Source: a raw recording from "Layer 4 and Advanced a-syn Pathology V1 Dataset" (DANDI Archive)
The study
Alpha-synuclein preformed fibrils, which seed Lewy-like aggregates, were injected into mouse primary visual cortex (V1), and neuronal calcium was imaged there in vivo months later, in layer 4 and, in another mouse line, at an advanced stage of pathology.

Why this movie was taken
It is one of many runs, spontaneous or with visual stimulation, collected to follow V1 activity. This is a spontaneous run in live Scnn1a-Cre:GCaMP8s mouse 1151, 5 months after injection; the file does not say whether it got fibrils or was a control. Two-photon imaging of GCaMP8s, targeted mainly to layer 4 excitatory neurons, which brightens when they fire; aggregates are not labelled. Left: fluorescence, fixed contrast. Right: same field, rise above each pixel's 30th percentile in this clip (dF/F, black 0%, white +111%); fine speckle is noise, embossed edges are tissue motion. The clip is 59.6 s, 150 frames about 0.4 s apart, each averaging 4 raw frames taken at 10 Hz (raw frames 2300-2899 of 3000), so very brief events are blurred. Frames were rigidly aligned (largest shift 1 px) and smoothed; bleaching was not corrected. Scale not recorded; the view may be rotated or mirrored.

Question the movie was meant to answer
Without a programmed visual stimulus, which cells in this field change in calcium signal, when, and how are any changes distributed in space and time?

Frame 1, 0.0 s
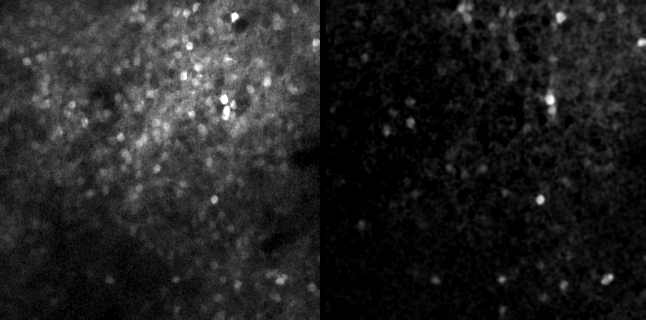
Layer 4 excitatory neurons, the main cortical target of visual thalamic input in V1, are sitting here in a sparsely active state. They are driven by thalamic axons and by each other, restrained by local inhibitory neurons, and pass activity on, largely to layer 2/3. When one spikes, voltage-gated channels admit calcium, which GCaMP8s binds and reports as brightening; the signal outlasts the spikes, so it tracks recent firing rather than single action potentials. With no programmed stimulus, firing should reflect ongoing thalamocortical and recurrent drive, and behavioural state. The wider study asks whether seeded alpha-synuclein pathology alters such activity, but this animal's treatment is unknown and aggregates are unlabelled.

Many somata are visible in fluorescence amid diffuse neuropil, yet most barely exceed their own low level in dF/F, so their brightness probably reflects indicator expression or resting calcium. A scattered minority is clearly elevated: two adjoining neurons, an isolated cell some distance away, and a few near the field's margins. Between them the neuropil is only faintly raised, which argues against a strong field-wide event at this moment. The dark, cell-free patches are probably blood vessels or their shadows. One frame cannot show whether the elevated cells are starting to fire or still clearing calcium.

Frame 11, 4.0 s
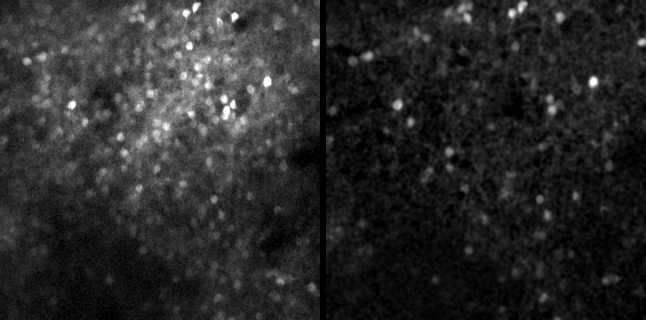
The layer 4 population stays sparsely active, but different neurons take over. A cell to one side of the adjoining pair rises within 0.8 s and stays high through 4.0 s, with a thin process briefly visible beneath its soma. GCaMP8s signals from a few spikes normally decay within about a second, so this plateau probably reflects repeated firing.

The adjoining neurons are not locked together: one is high until 2.0 s and then falls, while its partner strengthens by 0.8 s and outlasts it. Being neighbours is therefore not enough to impose identical output. The isolated cell elevated at the start also declines, dropping by more than a third between 1.6 and 2.0 s and falling further after that, probably as firing drops and calcium is pumped out.

From 2.4 s, two cells near one margin brighten, and by 4.0 s a distant neuron and several weaker somata join, with no visible spreading front. Scattered recruitment suggests shared drive reaching selected cells, or independent firing. Diffuse neuropil signal flickers, so it doesn't establish a population event.

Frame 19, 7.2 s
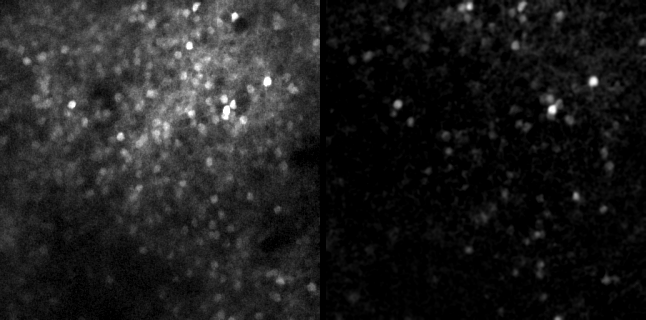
Background activity ebbs across the layer 4 population while a few neurons keep firing or start anew. The diffuse neuropil signal is slightly raised around the middle of the field at 6.0 s, then drops by 6.8 s and is lower still at 7.2 s, while many weakly elevated somata fade. Less shared synaptic drive would probably lower both, although a small focus shift could contribute; bleaching is too slow.

Individual cells do not simply follow this decline. The distant neuron raised at 4.0 s stays high to 6.0 s, then dims. The partner neuron of the original adjoining pair, raised since the start in a tight cluster beside a dark patch, strengthens again between 5.6 and 6.8 s and holds to 7.2 s, while the neuron that first led the pair stays well below it and is fading by 7.2 s. The two have exchanged dominance, again showing separate output from adjacent cells. The nearby plateau neuron remains high, so it is probably still firing repeatedly. Two central somata brighten at 6.0 s and then weaken, consistent with brief bursts.

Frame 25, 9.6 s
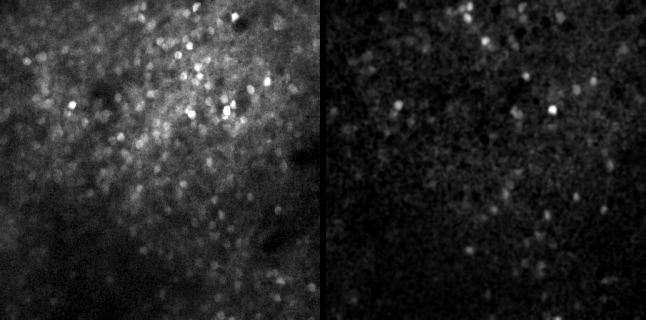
The layer 4 population exchanges active members again while diffuse activity partly recovers. The long-plateau neuron finally winds down: its signal holds to about 8.0 s, then falls stepwise to about half its plateau by 9.6 s. That is slow for GCaMP8s after a few spikes, so firing probably tapered, although clearance of calcium built up over a long train would also stretch the decay. The bright neuron in the nearby cluster stays high throughout, so the decline isn't a shared shutdown.

Meanwhile, one neuron toward a margin emerges from 7.6 to 8.4 s and is strong by 8.8 to 9.2 s. A touching central pair and another soma between them and that neuron also rise, mostly from 8.4 to 9.2 s. Their close timing hints at common input, but intervening cells stay quiet and no travelling front appears. The neuropil is more raised at 9.6 s than at 7.2 s, consistent with returning synaptic drive, though a slight focus change could add to it.

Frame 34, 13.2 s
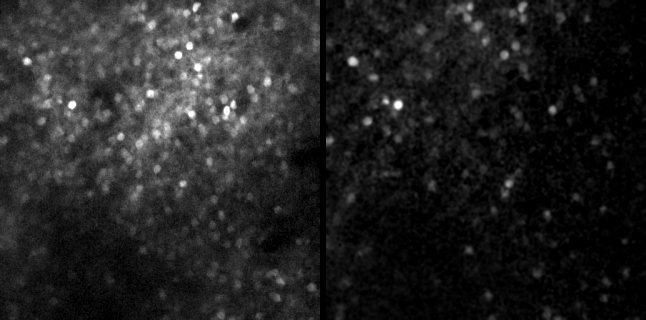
Activity in the layer 4 population shifts from one side of the field toward the other, through separate handovers rather than a wave. The cluster neuron beside the dark patch stays high to 11.2 s, then drops by 12.0 s to a moderate signal that persists at about half its plateau, so its firing probably slowed rather than stopped. The distant neuron first seen rising at 4.0 s, still moderate at 9.6 s, strengthens by 10.8 s and stays strong to 13.2 s, probably through repeated firing. On its side, a more marginal cell joins by 12.0 s and two smaller signals beside it by 12.8 s, hinting at shared local drive.

By contrast, a neuron near the opposite margin peaks around 10.4 s and fades over the next second or two, as expected for a short burst followed by calcium clearance.

The neuropil falls by 12.0 s, then recovers mainly on the newly active side. That fits regionally biased synaptic input; a slight tilt or focus shift is a weaker explanation, because the steady cell bodies keep their position and sharpness.

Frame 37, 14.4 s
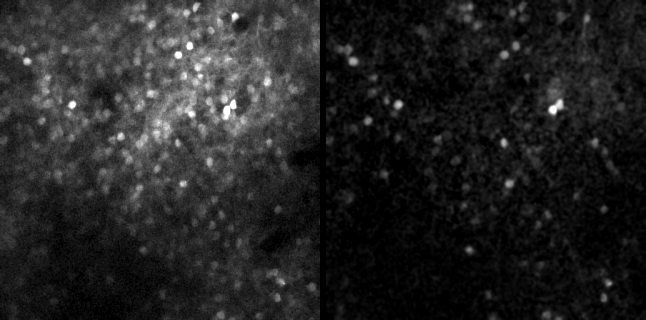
Firing swings back toward the cluster beside the dark patch, and two touching neurons now rise together. The one that had stayed moderately active since 12.0 s strengthens slightly at 13.6 s, then jumps by 14.0 s. A side neighbour, only weakly raised during the earlier episode, brightens with it and gains further by 14.4 s. Their output is therefore sometimes shared and sometimes largely separate, probably because common input drives both only on some occasions, though light spilling between touching somata may add to the match. A diffuse patch also rises over and beyond the soma that first led the original pair, possibly from weak firing of that cell, active neurites or an out-of-focus cell.

Another neuron on this side switches on by 14.0 s and holds. Across the field, the strong neuron and its marginal companion dim gradually, consistent with slowing firing.

Neuropil drops at 13.6 s, then recovers, by 14.4 s mostly around the cluster's side, where thin processes become visible. The dip leaves the cell pattern in place and in focus, so a brief fall in shared drive is likelier than tissue movement; dendritic or axonal calcium could explain the processes.

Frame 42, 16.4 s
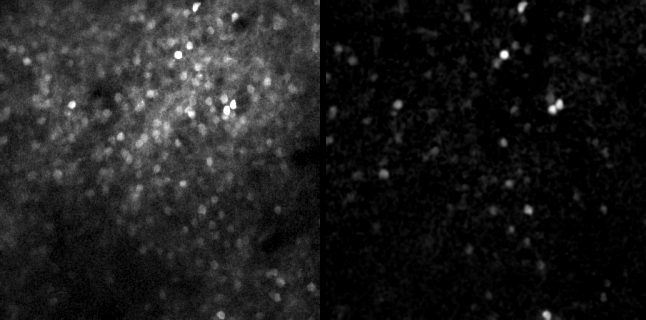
The touching cluster neurons keep their output high together while other layer 4 cells are recruited around them and the diffuse drive wanes. Both stay strong from 14.4 to 16.0 s and ease only slightly by 16.4 s. That is too long for one brief burst, so both are probably still firing. The diffuse patch beside them nearly vanishes by 15.2 s, and most of the surrounding neuropil signal falls too. Sustained somatic firing therefore need not come with raised local neuropil, though a focus shift could exaggerate the drop. By 16.4 s the soma that first led the original pair brightens weakly beside them, so all three cluster members are now raised, to very different degrees.

A neuron on the same side, moderate at 14.4 s, climbs at 15.2 s, jumps by 15.6 s and holds, while the cell beside it fades. A cell near the closest margin rises over the same interval, peaking around 16.0 s. One far across the field joins at 15.6 s, and others near the opposite margin strengthen towards 16.0 to 16.4 s. These scattered, staggered onsets again suggest selective input rather than a wave. The earlier strong neuron across the field and its marginal companion continue to fade.

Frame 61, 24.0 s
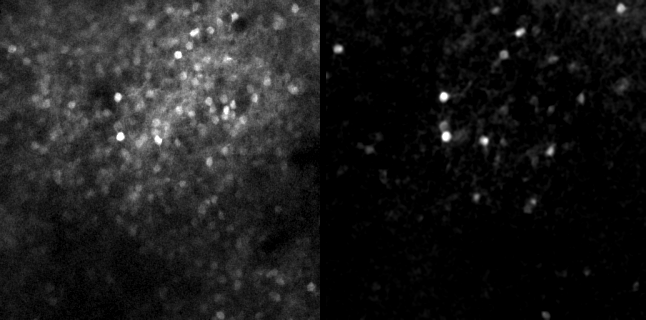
The layer 4 population sinks into a near-silent lull, then restarts with a largely different set of active neurons. The touching cluster neurons stay raised at 17.6 s, the lower one more strongly, then fade through 18.8 to 20.0 s. A central cell peaks near 17.6 s and decays gradually. By 21.6 s only faint somatic signals remain, and fluorescence in densely labelled tissue is about a fifth lower than at 16 s. Focus slips briefly around 19.2 to 20.4 s, but the steady somata are as sharp as usual by 21.2 s while the tissue is still dim, so the lull is probably a real fall in shared drive. The tissue also jitters about twice as much as before, so the animal may have moved or changed behavioural state. In awake barrel cortex, shared ongoing input to layer 4 depends on recurrent cortical firing rather than the thalamus [PMC5027246], so the local network could itself fall quiet.

Activity returns by 22.8 s, led by a neuron beside the dark patch on the opposite side from the cluster. By 24.0 s it is stronger and a thin process is visible, probably a dendrite. Two nearby neurons climb from weak to strong, and two far-apart marginal cells join. This clustered yet scattered recruitment, with neuropil recovering mainly on one side, suggests regionally biased input returning. The touching cluster neurons, still quiet, are not recruited.

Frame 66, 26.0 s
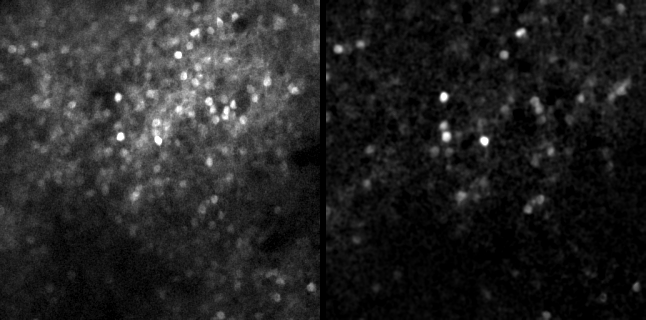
The restarted layer 4 activity broadens: the strongest neurons mostly keep going while weaker ones join. The neuron beside the dark patch stays high throughout, probably still firing repeatedly, but its thin process is lost after 24.4 s. Faster calcium clearance in a thin neurite could explain that, as could a slight focus shift. Of its two strong companions, one keeps climbing to the top of the display range by 24.8 s and holds, with a short process beneath its soma, while the other eases slightly by 26.0 s, so they may be starting to diverge.

Other cells diverge more clearly. One neuron peaks around 24.8 to 25.2 s and then eases, and one of the far-apart marginal cells fades. The other stays raised and gains an active neighbour from 24.8 s. On the cluster's side, a short row of adjoining somata builds gradually to 26.0 s, consistent with local shared input. Neuropil fluctuates but is more widely raised by 26.0 s than at 24.0 s, which fits broader synaptic drive returning.

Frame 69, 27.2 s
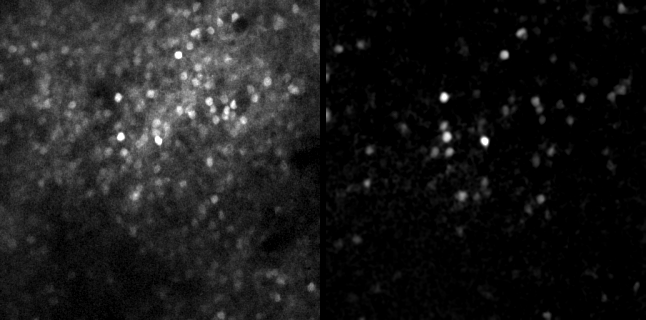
Shared background activity collapses across layer 4 while the strongest neurons keep their output. Neuropil is still widely raised at 26.4 and 26.8 s, then falls almost everywhere within the next 0.4 s, by about a tenth in densely labelled tissue and less in dim tissue. The tissue shifts sideways at 26.8 s, but by 27.2 s it is back in place with cells as sharp as usual, so a brief synchronous loss of synaptic drive is likelier than defocus, although a momentary illumination change cannot be excluded.

The neuron beside the dark patch and both strong companions stay high through 27.2 s, one companion slightly below the others, so all three are probably still firing. A soma just below the easing companion strengthens by 26.8 s and only partly eases, while a neuron farther toward the near margin brightens and holds, so some cells gain activity as the background falls.

On the cluster's side, the row of adjoining somata is clearest at 26.4 to 26.8 s, then weakens together with the background, consistent with fading common input. The two neighbouring marginal cells also dim, probably as firing slows and calcium clears.

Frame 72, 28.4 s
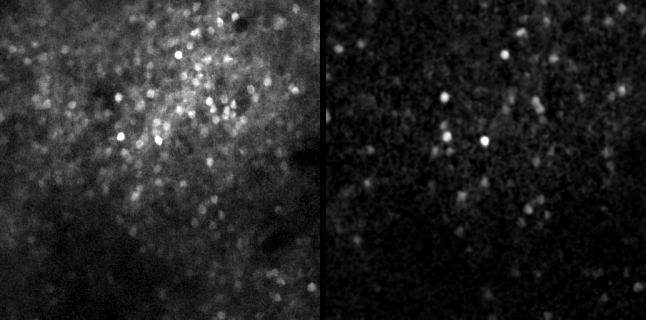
Layer 4 keeps its strongest neurons firing as weak background activity returns and minor participants exchange. Neuropil recovers partly within 0.4 s of its low and then holds through 28.4 s. The low was therefore a momentary dip in shared input rather than a lasting loss, since the cells kept their place and sharpness through it; a brief illumination change remains possible.

The neuron beside the dark patch and the easing companion decline slightly, while the strongest companion stays at the top of the display range and briefly shows its short process again at 28.0 s, probably a dendrite crossing the focal plane. The soma below the easing companion fades, as does the neuron toward the near margin, consistent with slowing firing and calcium clearance.

One small soma on this side brightens at 27.6 s and drops to about half by 28.4 s, probably a short burst. Across the field, one cell of a loose group fades as its neighbour strengthens by 28.0 s, and separate cells toward two margins rise by 28.4 s. Output continues to shift locally without a wave.

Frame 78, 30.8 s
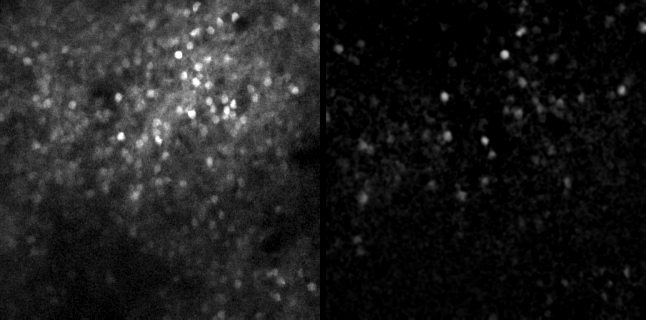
The long-running layer 4 ensemble begins to wind down, with single neurons still taking over locally. The strongest companion stays at its peak to about 30.0 s, then falls steeply to a little over half by 30.8 s, as expected when sustained firing slackens and calcium is pumped out. A soma close to it brightens at 29.6 s and lasts to 30.4 s, so it starts firing while its neighbour is still high and does not simply replace it. The neuron beside the dark patch dims by 29.2 s and rebounds at 30.4 s, suggesting a pause and renewed firing.

Across the field, a marginal neuron jumps at 28.8 s, holds high to 30.0 s and then fades, probably a sustained burst. Another neuron, active since the restart, is near its strongest from 28.8 to 30.4 s before it too declines. The loose group is nearly gone by 30.0 s, while a few central somata rise by 30.4 s.

Neuropil swells around 29.2 to 29.6 s, then drops to a deep low at 30.8 s. Weaker synaptic drive could explain that; the tissue moves sideways at 30.4 s, but the steady cells stay as sharp as usual at 30.8 s, so loss of focus is a weaker explanation.

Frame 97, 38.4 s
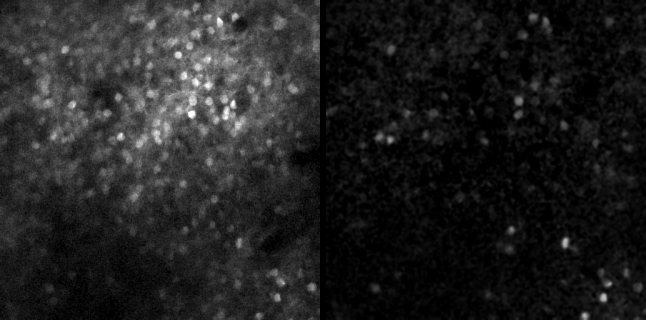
Layer 4 falls into a second near-silent lull and then, as at 24.0 s, restarts with a largely different set of neurons. Neuropil collapses at 31.2 s, flickers back weakly at 32.0 to 32.4 s and then goes dark again. The isolated somata still bright at 30.8 s fade through 32.0 s, and by 33.2 to 34.4 s only weak signals remain. Shared thalamocortical and recurrent drive has probably dropped. The cell pattern stays as sharp as at other times, and several of these somata stay dim after the neuropil recovers, so a real fall in firing is likelier than defocus. As in the first lull, the tissue jitters about twice as much as usual, hinting at movement or a change of behavioural state.

A few cells in a marginal group begin to rise by 34.4 s, while the background is still low, then strengthen by 37.2 s and hold. Across the field, three neighbouring neurons are active by 35.6 to 36.0 s. The outer one then fades, while the other two outlast it. Near the marginal group, a previously quiet neuron is strong at 37.2 s and still raised at 38.4 s. These separated local groups suggest selective returning input or local coupling, with no visible spreading front.

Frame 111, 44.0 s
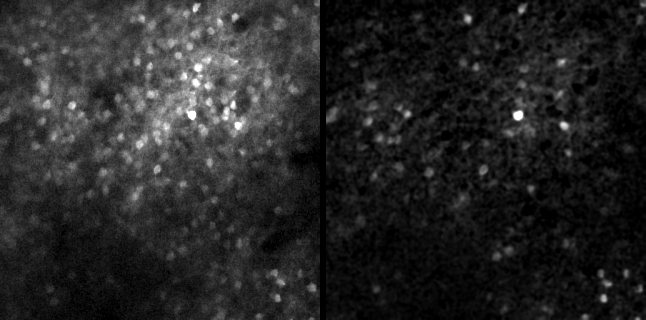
Layer 4 firing continues to pass between neighbours, ending with one central neuron firing much harder than the rest. Of two adjoining central cells, the upper one leads at 38.4 to 39.2 s, and the lower draws level by 40.4 s. By 42.0 s the upper has faded while the lower stays raised, then between 43.2 and 44.0 s the lower jumps far above the others. That suggests a shift from moderate firing to a high-rate burst. The diffuse patch beneath it at 44.0 s may be its dendrites or nearby active cells and neurites.

The neuron near the marginal group, strong to 39.2 s, declines in steps until faint at 44.0 s, probably as firing tapers, while members of that group persist. A cell near the opposite margin strengthens from 41.2 s, and another beside the central region brightens at 44.0 s.

Neuropil rises by 39.2 s, dips at 41.2 s and recovers by 44.0 s, consistent with fluctuating synaptic drive. Dark cell outlines at 44.0 s come from a small sideways movement of the tissue, which would not explain a surge so confined to one soma.

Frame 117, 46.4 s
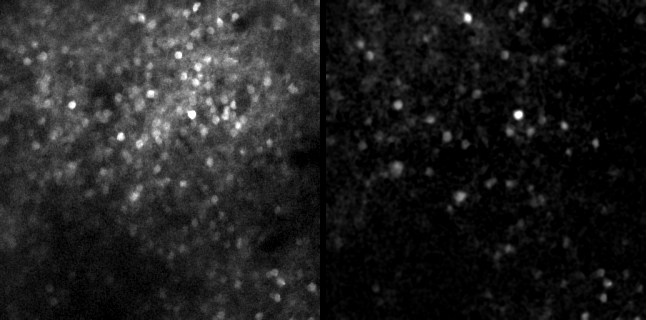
The central layer 4 neuron keeps firing hard while a loosely synchronous group switches on to one side of it, the broadest recruitment so far: at 45.2 to 45.6 s about 60 somata are clearly raised, against about 40 at earlier peaks. The central signal stays at or near the top of the display range for the whole interval, too long for a few spikes, so high-rate firing probably continues. The patch beneath it separates into two rounded bodies from 44.4 s and persists, so it is more likely two active somata than dendrites.

On the group's side, one neuron climbs at 44.8 s and is strong by 45.2 s, when a broader patch below it and an elongated one nearer the centre also brighten. Two marginal cells follow by 45.6 s, and another soma between them and the centre by 46.0 s. Neuropil swells at 45.2 to 45.6 s, so a shared input pulse probably recruited these scattered cells; most then ease.

Meanwhile, the bright neuron on the central cell's other side fades after 45.2 s. Neuropil falls by 46.4 s, most deeply on that side, suggesting regionally weaker drive or a slight tilt.

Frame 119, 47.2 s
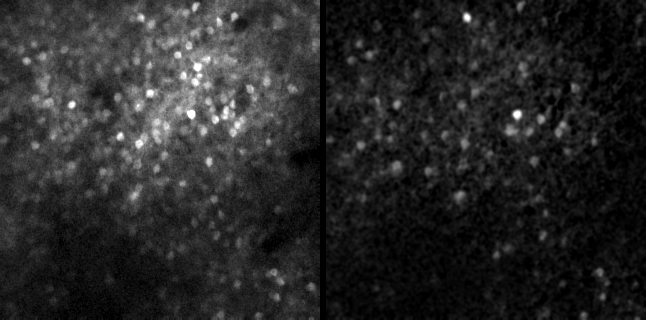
The central layer 4 neuron keeps its output near maximal as background signal returns around it, so its high-rate firing probably continues; the two somata beneath it remain moderately active. A distant marginal neuron also stays bright throughout, though it does not necessarily share input with the central cell.

Other cells lose activity despite the rising background. Much of the group recruited around 45 s eases further, a soma near one margin fades by 46.8 s, and two small somata below the centre are weak by 47.2 s, as expected when short bursts end and calcium clears. The bright neuron beside the central region instead stops falling and holds at about half its earlier level. One soma between the group and the central neuron strengthens at 46.8 s and largely holds.

Neuropil recovers across much of the field by 46.8 s, consistent with returning synaptic drive. The embossed edges come from a small sideways movement of the tissue, so the apparent rise of a few cells beside the dark patch is uncertain evidence of new firing.

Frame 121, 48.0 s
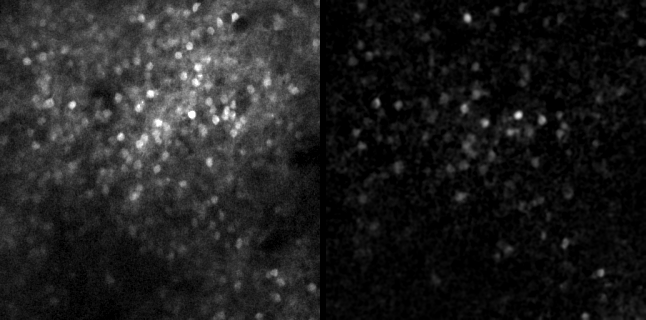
The central layer 4 neuron and the distant marginal one finally ease as shared activity ebbs, while a few cells near the centre start firing. The central neuron remains the strongest but drops below its plateau by 48.0 s, and the marginal one dims further. Their firing has probably slowed, with calcium still clearing. The two somata beneath the central cell weaken too, as do several members of the earlier side group.

Against this decline, a neuron a few cell diameters from the central cell, barely raised at 47.2 s, appears by 47.6 s and strengthens by 48.0 s, also brightening in fluorescence. A second soma a little farther out, already rising at 47.2 s, strengthens at 47.6 s and holds, and a cell toward the margin on that side peaks at 47.6 s, so these three may share a brief input.

Neuropil falls stepwise across most of the field, consistent with waning synaptic drive. Refocusing may contribute, but it would not readily explain selective gains alongside losses.

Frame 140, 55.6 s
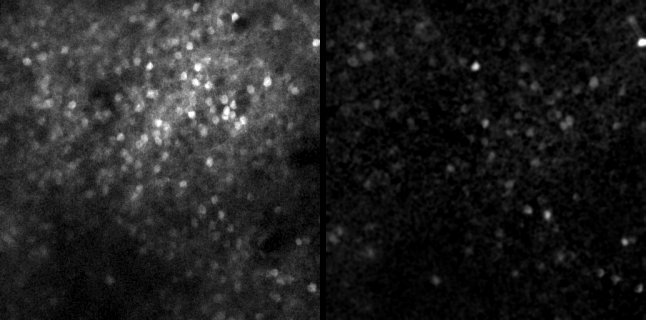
Shared drive dips and recovers across layer 4, and firing passes from the central neuron to a new set led by one intensely active cell at the field's edge. Neuropil is almost silent at 49.2 s, when the central neuron is already well down from its plateau. Background returns by 50.4 s, but that neuron does not recover and stays below half its plateau, so its long episode has probably ended. The cells stay in place and as sharp as usual at 49.2 s, which makes a focus shift an unlikely cause of the dip.

The edge neuron, already active in the first seconds of the clip and silent for most of the time between, climbs from 49.2 s, is very bright by 50.4 s and then stays at or near the display ceiling to 55.6 s, too long for one brief burst. Repeated high-rate firing is likely, and the thin process visible at 55.6 s is probably its dendrite.

Two neighbouring central neurons and a neuron beside the dark patch also appear by 50.4 s. The two fade first, while the other lasts to about 52.0 s. Farther out, one neuron peaks around 53.2 s and declines as its neighbour strengthens by 55.6 s. Another jumps between 53.2 and 54.4 s and remains strong, while two weaker neighbours active at 54.4 s are gone by 55.6 s, suggesting brief shared input but different firing.

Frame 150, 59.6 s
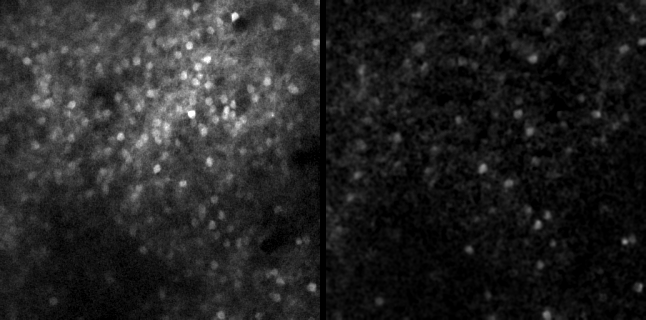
The intensely active edge neuron finally winds down as layer 4 hands firing to new cells. It stays at or near the display ceiling to about 57.2 s, then falls to under half its plateau by 59.6 s, so firing probably stopped or slowed sharply while calcium cleared. The strong neuron nearer the centre dims gradually, whereas one beside it rises by 56.0 s and fades by 57.6 s, consistent with a short burst.

A previously quiet neuron jumps by 57.6 s and holds through the neuropil low at 58.8 s, probably by repeated firing. In a small group farther on, one soma emerges by 56.8 s and overtakes its declining neighbour. Neuropil recovers by 59.6 s, so shared drive probably fluctuates.

Across the clip, sparse output passes among selected cells through bursts, plateaus and lulls, with no visible travelling wave. That fits selective input and local coupling; with treatment unknown, it cannot be attributed to alpha-synuclein.

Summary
Layer 4 excitatory neurons receive thalamic and recurrent input and are restrained by local inhibition; GCaMP8s reports the calcium that enters when they spike. Here the population stayed sparsely active and kept changing its members. In a tight cluster, one neuron was raised almost continuously from 0.0 to about 18 s: at first with one adjoining neuron, then largely alone around 9-13 s, then from 14.0 to past 17.6 s with a different touching neighbour. Activity sank into a near-silent lull by 21.6 s, restarted by 22.8 s with largely different neurons, and broadened to 26.0 s. A second lull, from 31.2 s and deepest at 33.2-34.8 s, again gave way to a new set. A central neuron surged between 43.2 and 44.0 s, held to about 47.6 s and then declined, and the widest recruitment of the clip came at 45.2-45.6 s. An edge neuron, active in the first seconds, became intensely active again from 50.4 to about 57.2 s and was below half by 59.6 s. Diffuse neuropil signal rose and fell together across the field, probably with shared synaptic drive. Focus slipped briefly at 19.2-20.4 s, but the abrupt drops at 13.6 and 27.2 s came with cells in place and in focus.

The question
The movie answers this partly. Without a programmed stimulus, a scattered minority of somata changed at any moment, some briefly and others for several seconds. Frames at 0.0, 14.4, 27.2, 46.4 and 59.6 s show the active set changing while many somata remain recognisable in fluorescence. Recruitment was distributed, sometimes in loose local groups (24.0 and 45.2 s). Onset times showed no orderly progression across the field at the restarts or at 45.2 s; 0.4 s averaging could hide a fast wave. The two lulls show population-wide variation, with fluorescence in labelled tissue about a fifth lower in the first. Exact spike timing and true synchrony remain unresolved because of averaging, and the strongest signals are clipped at the display ceiling. Treatment is unknown, so pathology cannot be assessed.

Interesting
1. One cluster neuron changed partners: high with one neighbour at 0-2 s, largely alone at 9-13 s, and with another at 14.0-17.6 s. Common input may reach such neighbours only on some occasions. Confidence is moderate, because light can spill between touching somata. Faster imaging with neuropil and neighbour correction, over long recordings, would test whether their correlation really switches.

2. Both lulls were followed by largely different active sets (3 of 13 strongly active somata returned after the first, none of 24 after the second). Shared drive or behavioural state may reset which neurons participate. The turnover is clear, but similarly low overlap also arose over 8-9 s without a lull, so a reset is unproven. Tissue jitter doubled during both lulls, which hints at movement, although two other runs, one from this mouse, showed no such link. In awake barrel cortex, correlated ongoing input to layer 4 depends on recurrent cortical firing rather than thalamic input [PMC5027246], so the network itself could also fall silent. Recording pupil, running and thalamic axons, with a calcium-independent marker to track focus, would separate these explanations.

3. Single neurons held very high signals for seconds (for example 0.8-8.0, 44.0-47.6 and 50.4-57.2 s). Sustained high-rate firing is likely; unusually slow calcium clearance is possible. The plateaus are clear, their mechanism is not. Cell-attached recording during imaging would distinguish them, and comparing fibril-injected with control mice would show any relation to pathology.

